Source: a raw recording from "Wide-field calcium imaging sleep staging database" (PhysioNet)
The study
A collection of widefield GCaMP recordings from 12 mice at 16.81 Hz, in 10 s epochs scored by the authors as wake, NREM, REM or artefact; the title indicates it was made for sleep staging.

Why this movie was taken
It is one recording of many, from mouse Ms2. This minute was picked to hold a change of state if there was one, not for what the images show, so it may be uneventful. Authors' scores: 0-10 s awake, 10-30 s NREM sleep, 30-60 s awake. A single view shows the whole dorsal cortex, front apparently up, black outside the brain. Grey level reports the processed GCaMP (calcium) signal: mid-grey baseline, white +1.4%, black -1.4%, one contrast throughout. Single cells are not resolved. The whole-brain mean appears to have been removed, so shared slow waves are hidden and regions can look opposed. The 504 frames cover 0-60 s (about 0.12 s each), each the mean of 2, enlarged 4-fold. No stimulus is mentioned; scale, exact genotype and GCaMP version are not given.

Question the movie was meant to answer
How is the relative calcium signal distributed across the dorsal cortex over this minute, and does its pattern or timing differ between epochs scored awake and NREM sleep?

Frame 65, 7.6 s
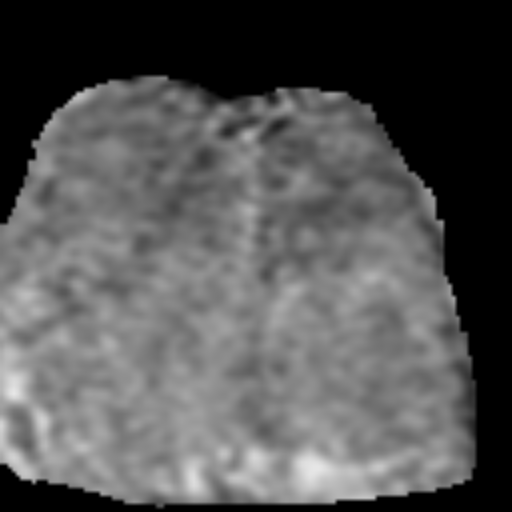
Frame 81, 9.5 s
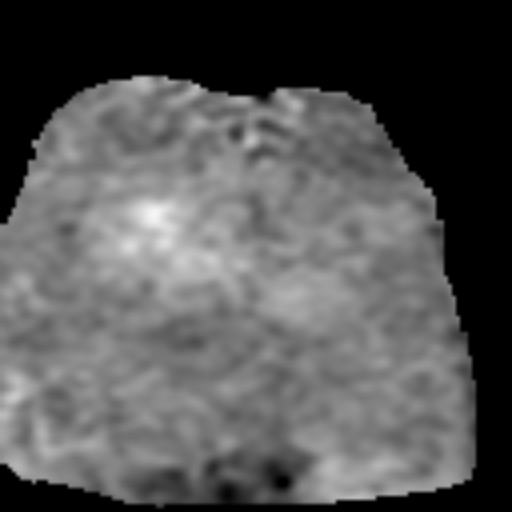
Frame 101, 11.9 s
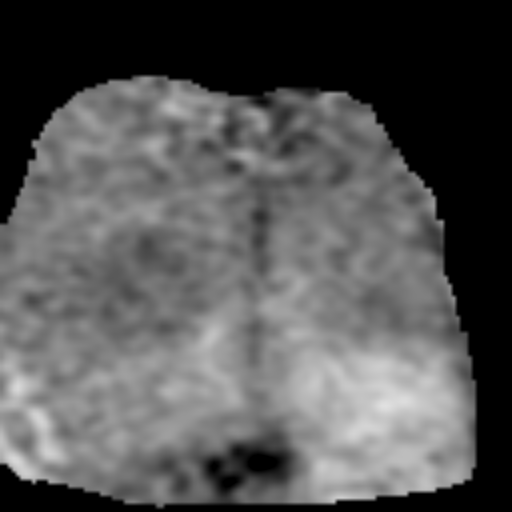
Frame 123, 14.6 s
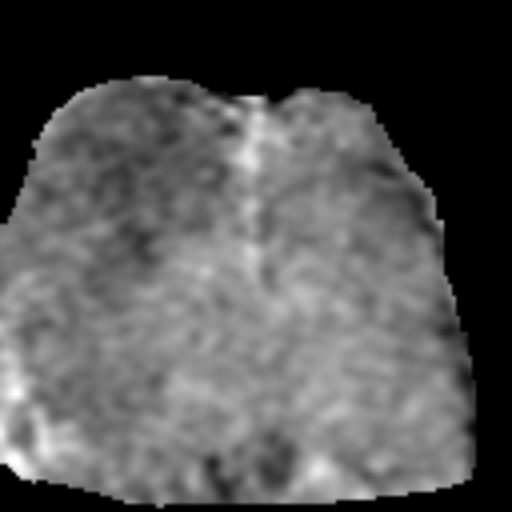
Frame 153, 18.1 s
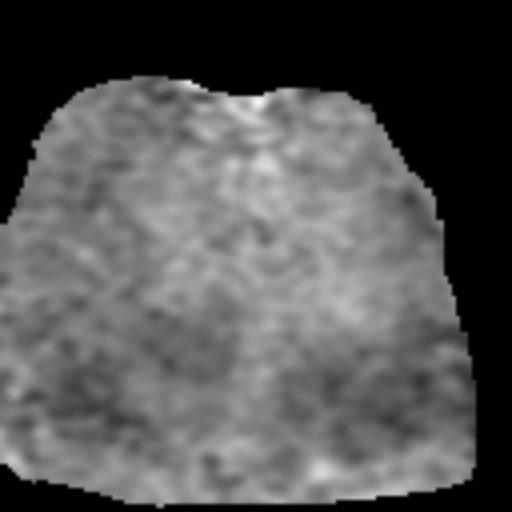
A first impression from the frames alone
The midline signal seems to follow sensorimotor activity with inverted sign, about one to two seconds later. Seen: the midline is often dark after sensorimotor rises and bright after sensorimotor deficits, in both scored states. Dark midline follows the rises near 2 s (dark at 3.3-6.8 s), 9.5 s (10.1-11.9 s), 18.7 s (20.5-21.9 s), 29.6 s (30.2-32.4 s), 42 s (42.7 s) and 47 s (47.8-49.5 s). Bright midline follows the deficits at 6.8 s (8.5 s), 12-15.8 s (13.6-17.1 s), 22.4-25.9 s (23.9-27.3 s), 45 s (46.2-46.5 s at the frontal midline), 50.8 s (51.8 s) and 57.5-58.7 s (59.9 s). The notes dropped an activity-linked blood explanation because the line was dark at 21-24 s while the front was low, but a lag resolves that case, since it follows the 18-20 s rise. Known: evoked blood volume changes lag cortical activity by roughly a second or two, and blood absorbs the light. Inference: the midline could act as a delayed vascular readout of sensorimotor firing. It would support a real neural origin for those swings, and it would imply incomplete haemodynamic correction. Bright-dark pairs at 53-58 s and earlier show that displacement also contributes, and the matching was done by eye.

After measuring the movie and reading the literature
Brain's midline vein seems to echo cortical activity
In three of four recordings of one mouse, a narrow spot over the front midline of the brain, probably a large vein, swings opposite to the movement and touch areas about one second later; leftover blood absorption is the likeliest cause, but movement and the way the average was removed have not been ruled out.

First, what is missing: no haemoglobin channel, no fluorescence before mean removal and no body-movement record exist in these files, so the cause is untested. The displacement check came out against the finding in four of six movies, and a delay is absent in two of six.

What is seen: the first reader noticed by eye that the midline darkens after sensorimotor cortex brightens and brightens after it dims. For the frontal end of the midline this is confirmed. In the main movie the spot correlates at -0.72 to -0.74 with sensorimotor cortex read 0.71 s earlier, beyond every surrogate, in the NREM epoch and the long awake epoch. Eleven of thirteen sensorimotor turning points are followed by the opposite midline sign. The delay is shorter than the reader's one to two seconds. The thin line does not show it as raw grey level.

Opposition is present in six of six movies, beyond all 30 mismatched pairs. A clear delay is present in three of six, all from mouse Ms2; Ms3 is borderline, and Ms2_fc9 and Ms11 have none. In Ms3 and Ms11 future sensorimotor signal predicts the spot slightly better than past signal.

What could cause it: blood absorption fits best. The spot is narrow and vessel-like, and this lab's earlier system measured oxyhaemoglobin 0.65 s after GCaMP. That a single-wavelength correction leaves a residue over a sinus is inference. Others have suspected the sagittal sinus of contaminating midline fluorescence.

Processing could contribute. Removing the global mean forces opposition at zero lag. My simulation shows that plain subtraction, over an unresponsive spot, could also create a lag if sensorimotor cortex leads the global wave; regression, the lab's published practice, could not. Debris spots and side rims do not share the trace, which argues against this without excluding it. Averaging pairs of frames (0.12 s) is too brief to create the lag; the one-minute excerpts hold few independent events, and some pixels of the spot saturate at the display limits, which blunts amplitudes.

Movement remains open. Proxy removal leaves -0.45 in this movie but moves the minimum to 0.24 s. Removing the main motion-like component changes little here but abolishes the Ms3 effect. Broader removal abolishes it here but also removes most sensorimotor signal.

The reader's inference that the echo proves a neural origin is weakly supported: the order agrees, but behaviour-linked movement or subtraction could give the same order. This is best treated as a quality warning, not a new phenomenon.

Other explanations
Displacement or focus shift following activity, about 20%. Removing rim and line-asymmetry proxies leaves window r -0.45 in the main movie, but with the minimum moved to 0.24 s, and -0.31 at 1.31 s in fc1 (p=0.003); the other four lose it. Removing the strongest motion-like component leaves -0.69 at 0.71 s here, but -0.07 in Ms3. Removing three to six fine-texture components abolishes it here (-0.05, -0.06), but they hold up to 81-84% of SM, so this cannot decide. Tilt and focus are untested.
Mean removal, about 20%. If the mean was SUBTRACTED and the spot is simply unresponsive, it would show the inverted global signal, and if sensorimotor cortex leads the global wave it would lag. A toy simulation gives median r -0.26, -0.44, -0.52 at lags 1.1-1.6 s for leads of 0.08, 0.3, 0.7 s; mean REGRESSION gives none (-0.06). Values this strong (r<-0.5) arise in 3% of runs at 0.08 s and 52% at 0.7 s. The lab's published practice is regression, with leads of at most 0.08 s. Against it: debris spots and the side rims do not share the FM trace (r -0.41 to 0.36), and the main posterior rim is at lag 0. Not excluded.
Arousal or locomotion acting separately on dural vessels, about 8%: the published early draining-vein change is an HbT decrease, the wrong sign for darkening.
Medial frontal neurons, about 2%: too narrow and too large (inference).

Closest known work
Nearest: PMC12119086 (opened, passages), haemodynamic occlusion measured with GFP by two-photon and widefield imaging; the authors suspect the superior sagittal sinus contributes more strongly in ACC. Same: sinus as contaminant. Left as new: a lagged, opposite-sign midline trace against remote sensorimotor calcium in processed data, in one mouse.
PMC5648115 (opened, passages): HbO2 0.65 s after GCaMP, absorption dips in raw fluorescence, ratio correction; similar delay, but cortical and measured under anaesthesia.
PMC11931294 (opened, passages): draining and meningeal veins lose HbT early in locomotion; same vessels, opposite early sign, no calcium.
PMC11792086 (opened, passages): GCaMP undershoot after peaks; residual HbO effect considered but judged unlikely there because corrected.
PMC10592480 (opened, passages): 1.5 s lag used for HbT. PMC8608657 (opened): ICA removal of haemodynamic components. PMC11177117 (opened): bone over the sinus left intact. PMC6284571 (opened, no match). PMC12462443 and PMC12358812 (opened): nothing on the sinus as a vessel signal in the passages read.

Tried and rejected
Fine-texture PCA as a displacement estimate: components are largely sensorimotor activity. Front-to-back propagation along the midline: inconsistent. Posterior midline as a second delayed readout: inconsistent. Breathing or pulse peak in FM: none convincing (1.8-3.9 times the median). Band-passing strengthens the peak (main -0.78 at 0.71 s, fc1 -0.72 at 1.19 s, Ms3 -0.65 at 0.59 s) but adds opposite side lobes, so it is not main evidence. Best-seed values up to -0.82 here are selected maxima and not used as evidence.

